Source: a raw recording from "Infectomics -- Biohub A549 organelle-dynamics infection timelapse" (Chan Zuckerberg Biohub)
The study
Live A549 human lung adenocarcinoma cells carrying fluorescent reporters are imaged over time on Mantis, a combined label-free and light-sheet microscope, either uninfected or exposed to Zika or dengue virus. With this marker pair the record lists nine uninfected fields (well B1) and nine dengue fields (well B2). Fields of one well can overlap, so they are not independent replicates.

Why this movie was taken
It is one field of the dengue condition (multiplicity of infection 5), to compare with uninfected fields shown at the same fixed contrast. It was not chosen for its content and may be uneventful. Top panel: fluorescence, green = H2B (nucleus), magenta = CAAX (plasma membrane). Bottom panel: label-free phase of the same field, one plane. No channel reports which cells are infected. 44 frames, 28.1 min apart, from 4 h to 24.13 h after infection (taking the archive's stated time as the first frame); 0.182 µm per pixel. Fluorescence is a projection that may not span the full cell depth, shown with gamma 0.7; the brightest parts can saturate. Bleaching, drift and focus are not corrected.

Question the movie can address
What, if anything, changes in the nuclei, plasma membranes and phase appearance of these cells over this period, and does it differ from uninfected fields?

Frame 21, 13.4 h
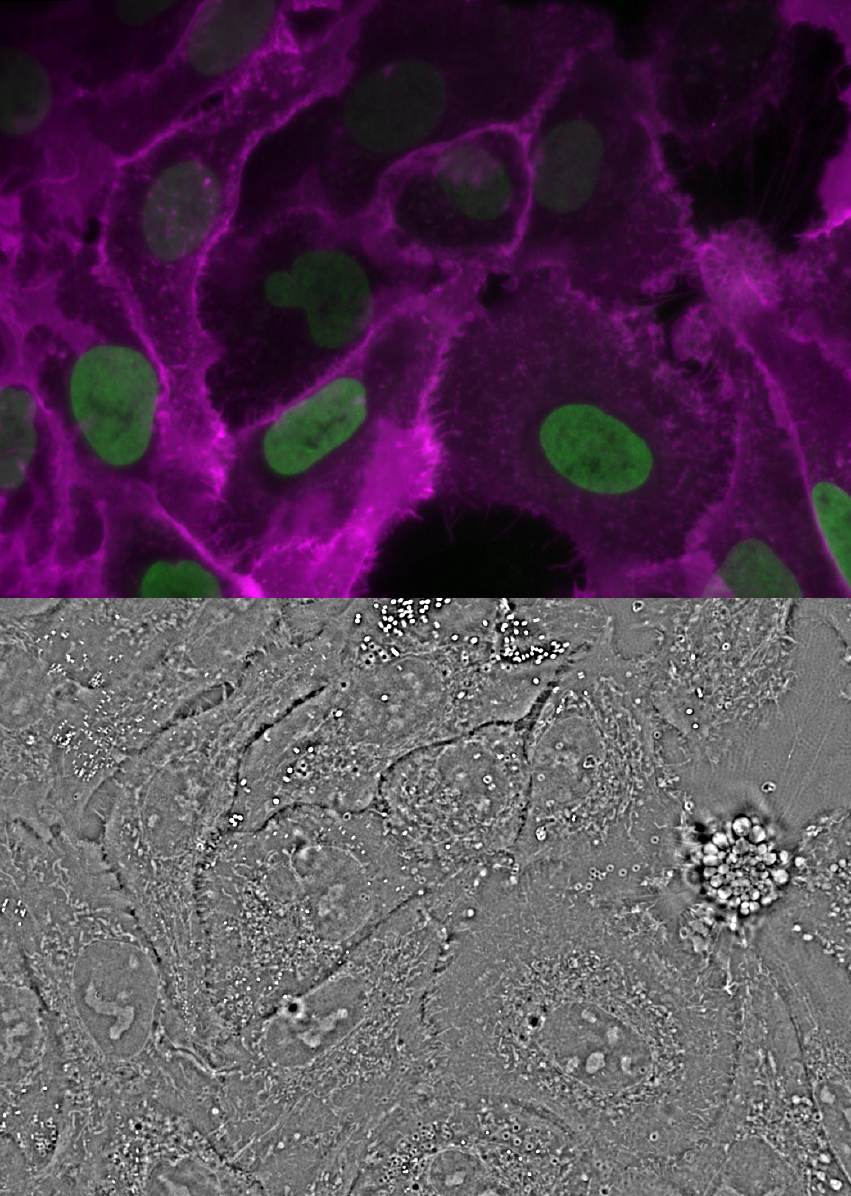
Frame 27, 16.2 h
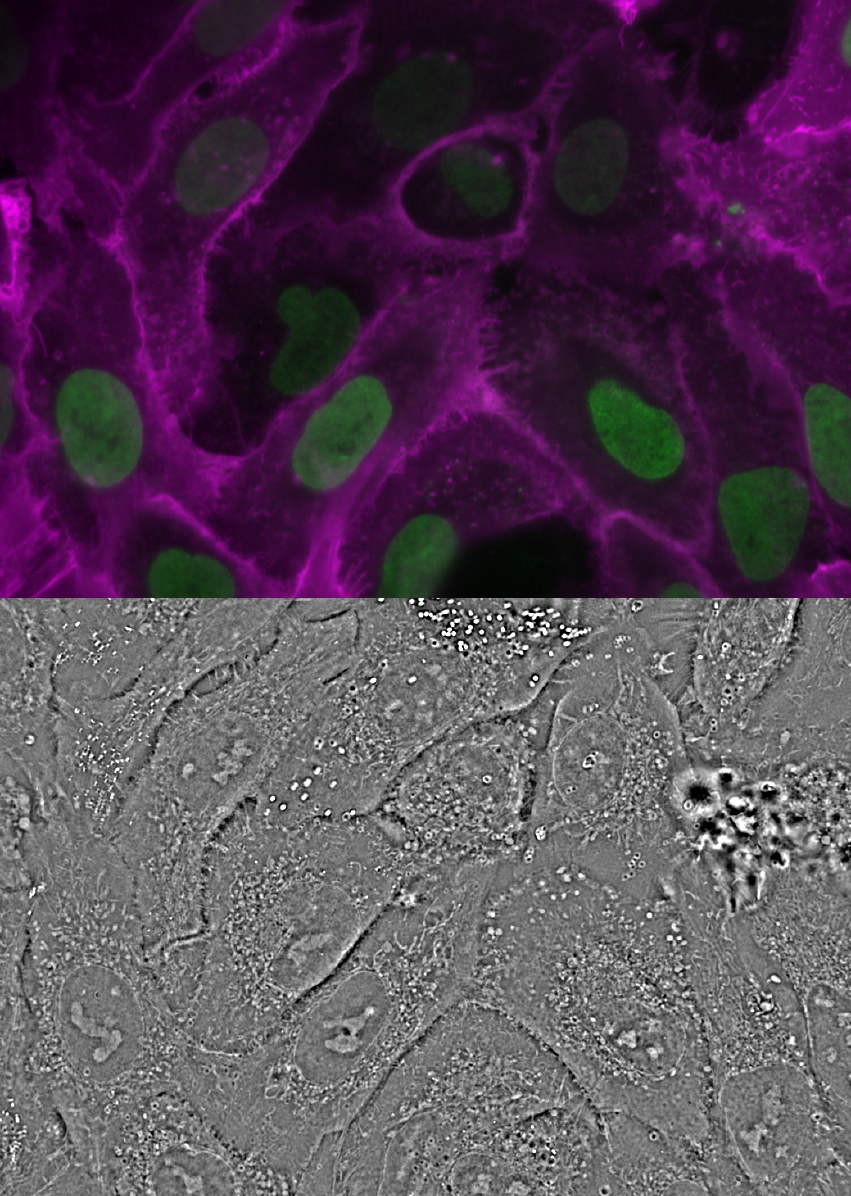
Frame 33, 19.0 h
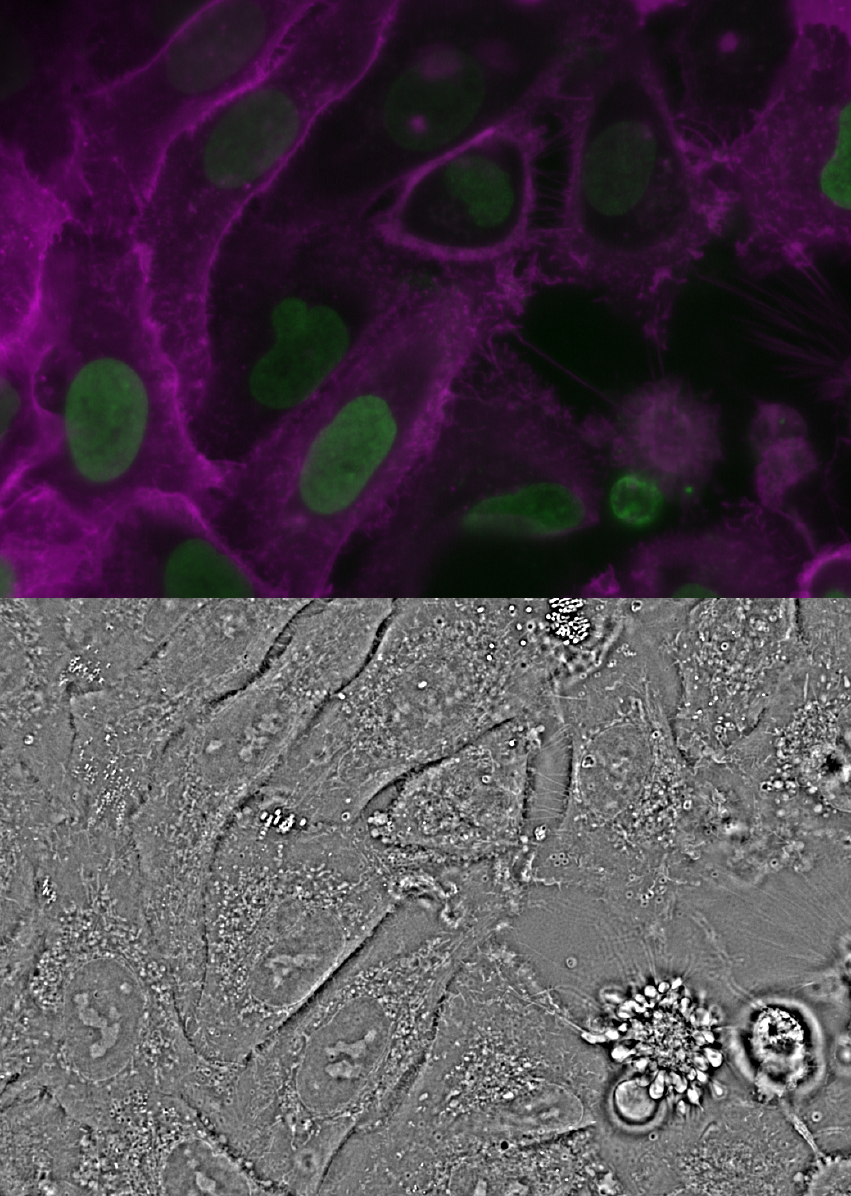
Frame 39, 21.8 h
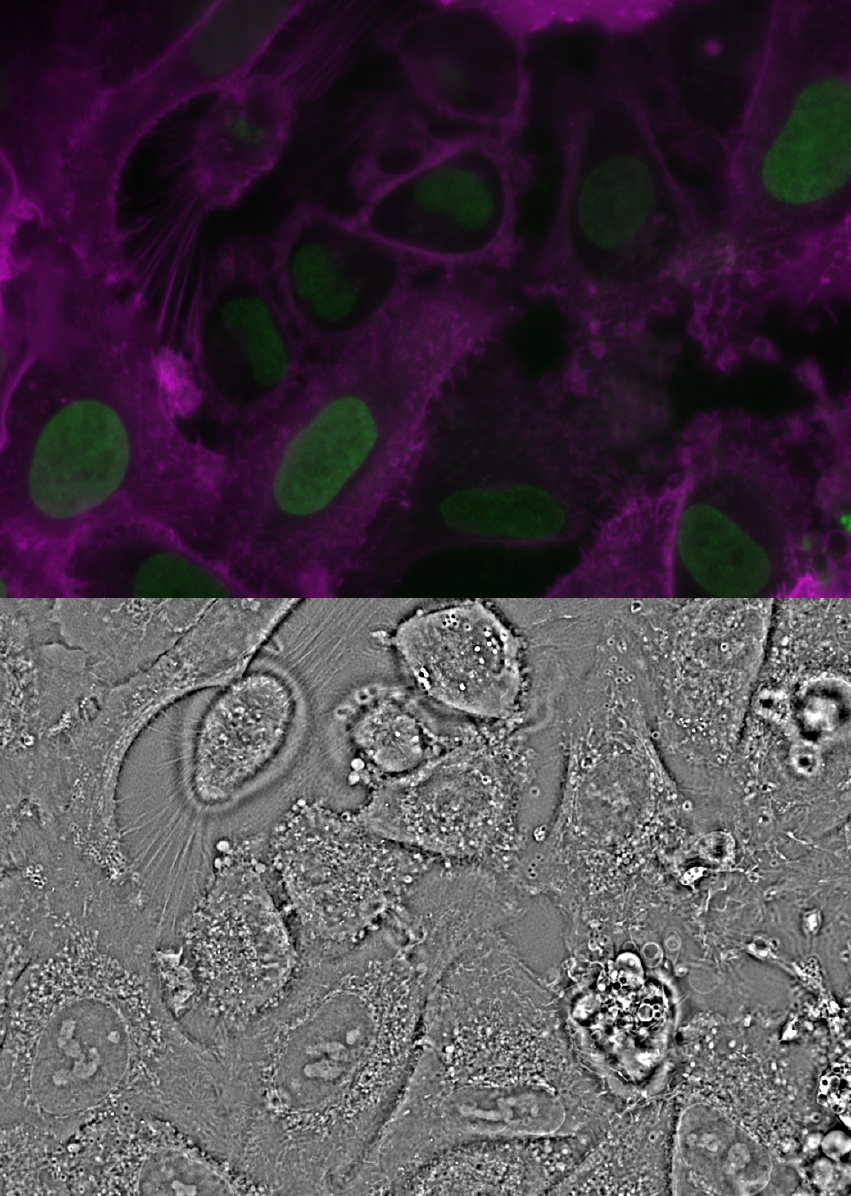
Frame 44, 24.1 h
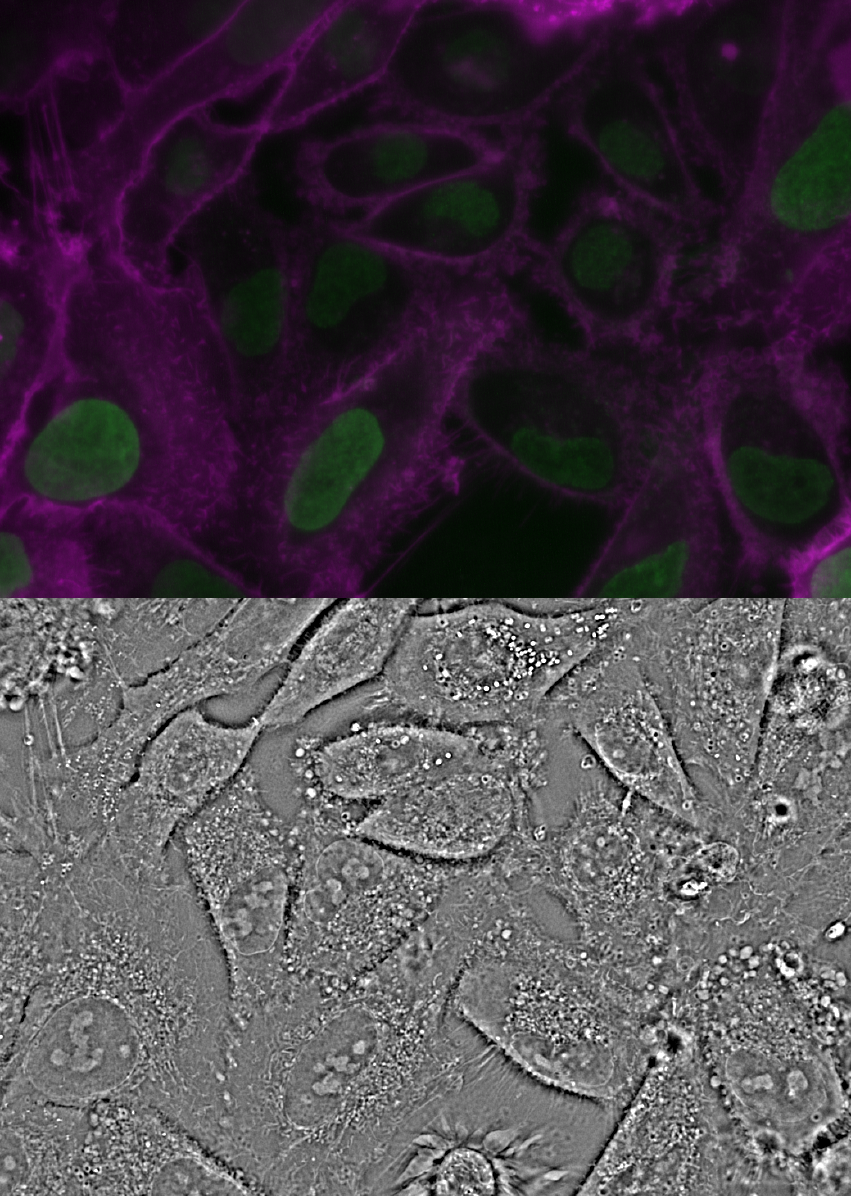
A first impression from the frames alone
Kidney-shaped nuclei face a CAAX-dark juxtanuclear zone, first in a cell that later dies and then in three non-dividing survivors. Seen: from about 14.8-15.2 h the large-nucleus cell has a CAAX-dark area on one side of its nucleus, rimmed by granular CAAX, while the nucleus narrows and indents; it collapses by 18.5 h. The triangular paired cell has an eccentric nucleus beside a CAAX-dark area from about 14.8 h, and that nucleus is indented by about 20.9 h. The bean-nucleus cell looks similar by 21.8-22.3 h and the elongated-nucleus cell by 24.1 h. None of the three survivors divides in view. Established: flaviviruses build replication sites on perinuclear ER and rearrange the cytoskeleton, and indented nuclei have been described in infected cells. Inference: the appearances may be stages of one process, making the zone a label-free candidate for infected cells. Alternatives are a large Golgi/centrosome region, migration polarity, or an optical section through a thicker cell. Indented nuclei also occur in an uninfected field.

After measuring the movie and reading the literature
Dented nuclei beside dark cytoplasm, also in uninfected cells
Some cells in this dengue-exposed field have a dented, off-centre nucleus next to cytoplasm that looks dark in the membrane channel, but all three uninfected fields examined show the same picture at similar frequency, so here it cannot serve as a mark of infection or of coming death.

Tests that would decide the cause (full-depth stacks, organelle stains, viral stains) cannot be run on these files, and blind fate scoring was not done. What follows concerns appearance and frequency only.

The first reader saw indented nuclei facing a zone dark in the CAAX channel, first in a cell that dies and then in three survivors, and proposed a possible mark of infection.

All 4 named cells have such a dark zone and 3 of 4 a clear dent. The proposed sequence does not hold. The 1 cell that dies never has a kidney-shaped nucleus: its solidity stays at or above 0.973, and after brief narrowing its area has largely recovered by frame 30, before collapse at frame 32. The triangular cell has its dark area by 5.4 h, not 14.8 h; only its dent is late, solidity falling from 0.970 to 0.901 between frames 36 and 42. The elongated cell gains its enclosed zone and dent within 28 minutes, as its outline draws in. A neighbour with a dark interior enters mitosis.

The appearance is present in 3 of 3 uninfected fields. In late frames about 59 of 228 dengue detections and 80 of 259 uninfected detections are both indented and beside a dark sector. These repeat the same cells, include some debris and come from one well each, so a small effect cannot be excluded. In uninfected B_1_002001 at least three cells show it; one met the dark criterion in 16 of 16 and the dent criterion in 15 of 16 listed frames.

One measurement goes against my reading: with coarser masks the joint fraction rises steadily in 2 of 3 dengue fields (0.16 to 0.37, 0.25 to 0.33) and in none of the uninfected ones. It ends close to the uninfected range, and small daughter nuclei and debris contribute in the main field, but this leaves some room for infection.

Phase shows uninfected dark zones crowded with granules, as beside the nuclei here. The preferred explanation, an inference, is that the partial-depth projection misses membrane above and below a thick cell, leaving a bright rim around organelle-filled cytoplasm, with an eccentric nucleus dented on that side. The projection alone could make the darkness. Perinuclear vimentin accompanies nuclear dysmorphia in TGF-beta-treated A549 cells without virus (PMC11647624).

A viral compartment is biologically reasonable: West Nile and Zika viruses gather replication membranes on one side of the nucleus in A549 (PMC13288479). It could exist in some of these cells, but this image feature cannot identify it. The record reports nothing on this.

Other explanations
1. Dengue replication compartment pressing on the nucleus, in at least some of these cells (about 10%). For: flavivirus compartments gather on one side of the nucleus, in A549 for West Nile and Zika (PMC13288479; also PMC10754076); late rise in 2 of 3 dengue fields. Against: similar frequency in 3 of 3 uninfected fields; present at 5.4 h in one cell. Untested: no infection channel.
2. A stage before death (about 3%). For: 1 of 4 named cells collapsed 3.3-3.7 h after its wedge. Against: its nucleus had rounded again; 0 of 3 kidney-nucleus cells in the main movie and 0 of 3 in uninfected B_1_002001 died in the frames viewed (two main-movie cells were dented only in the last 2 h, so follow-up is short); a neighbour with a dark interior entered mitosis.
3. Perinuclear vimentin denting the nucleus without virus. Compatible with the main explanation; untested here (PMC11647624).
4. Focus drift or bleaching alone (about 5%). For: signal fades through the film (supplied frames). Against: neighbouring cells in the same frames differ, and the elongated cell changes at f43-44 while the bean cell beside it does not.
Remaining probability: other causes, such as migration polarity or crowding.

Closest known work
Nearest opened for the infection reading: PMC13288479 (keyword passages). West Nile and Zika in A549: replication vesicles, ER, mitochondria and a vimentin cage gather on one side of the nucleus, in about 16% of West Nile-infected cells by 16 h and more later; this delays death pathways. Same: cell line, one-sided zone, time window. Different: dengue here, no viral or organelle stain, same appearance without virus. Passages returned for 'indent', 'kidney', 'deform' did not describe nuclear indentation.
Nearest opened for the dent: PMC11647624 (keyword passages). Vimentin accumulates at the concave side of dented nuclei in MDA-MB-231; in A549, TGF-beta raises perinuclear vimentin and nuclear dysmorphia, largely prevented by vimentin loss. Different: fixed cells, TGF-beta, no membrane marker.
PMC10754076 (keyword passages): flaviviruses concentrate ER into perinuclear compartments, filmed live; no passage on nuclear indentation returned.
PMC10766649 (keyword passages): SUN2 and cytoskeleton in flavivirus replication; none on nuclear deformation returned.
Abstracts only: PMC7290758 (Golgi compact around centrosome in G1), PMC12968617 (vimentin cage in dengue and Zika).
Left as new: only the joint appearance in live CAAX/H2B images, which is not specific to infection.

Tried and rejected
The first indentation-depth measure was discarded for the large nucleus: it gave 12-16 px at f5-19 for an oval nucleus, a mask fault; the refined segmentation gave 1-4 px for f20-31. The uninfected single-cell tracks and the quarter-by-quarter trend still rest on the coarse masks. Segmentation failed for the elongated cell at f44, the triangular cell at f12 and, in the coarse version, the bean cell at f42. Positive control, partial: refined solidity finds the visible dent in the triangular cell (f38-44) and drops when the bean cell dents, but the bean cell straddles the 0.96 cut-off and the elongated cell at f44 is missed; the counts therefore undercount mild dents in all fields. No blind scoring, no fate for every dark-zone cell, no p-values (repeated cells, one well per condition).

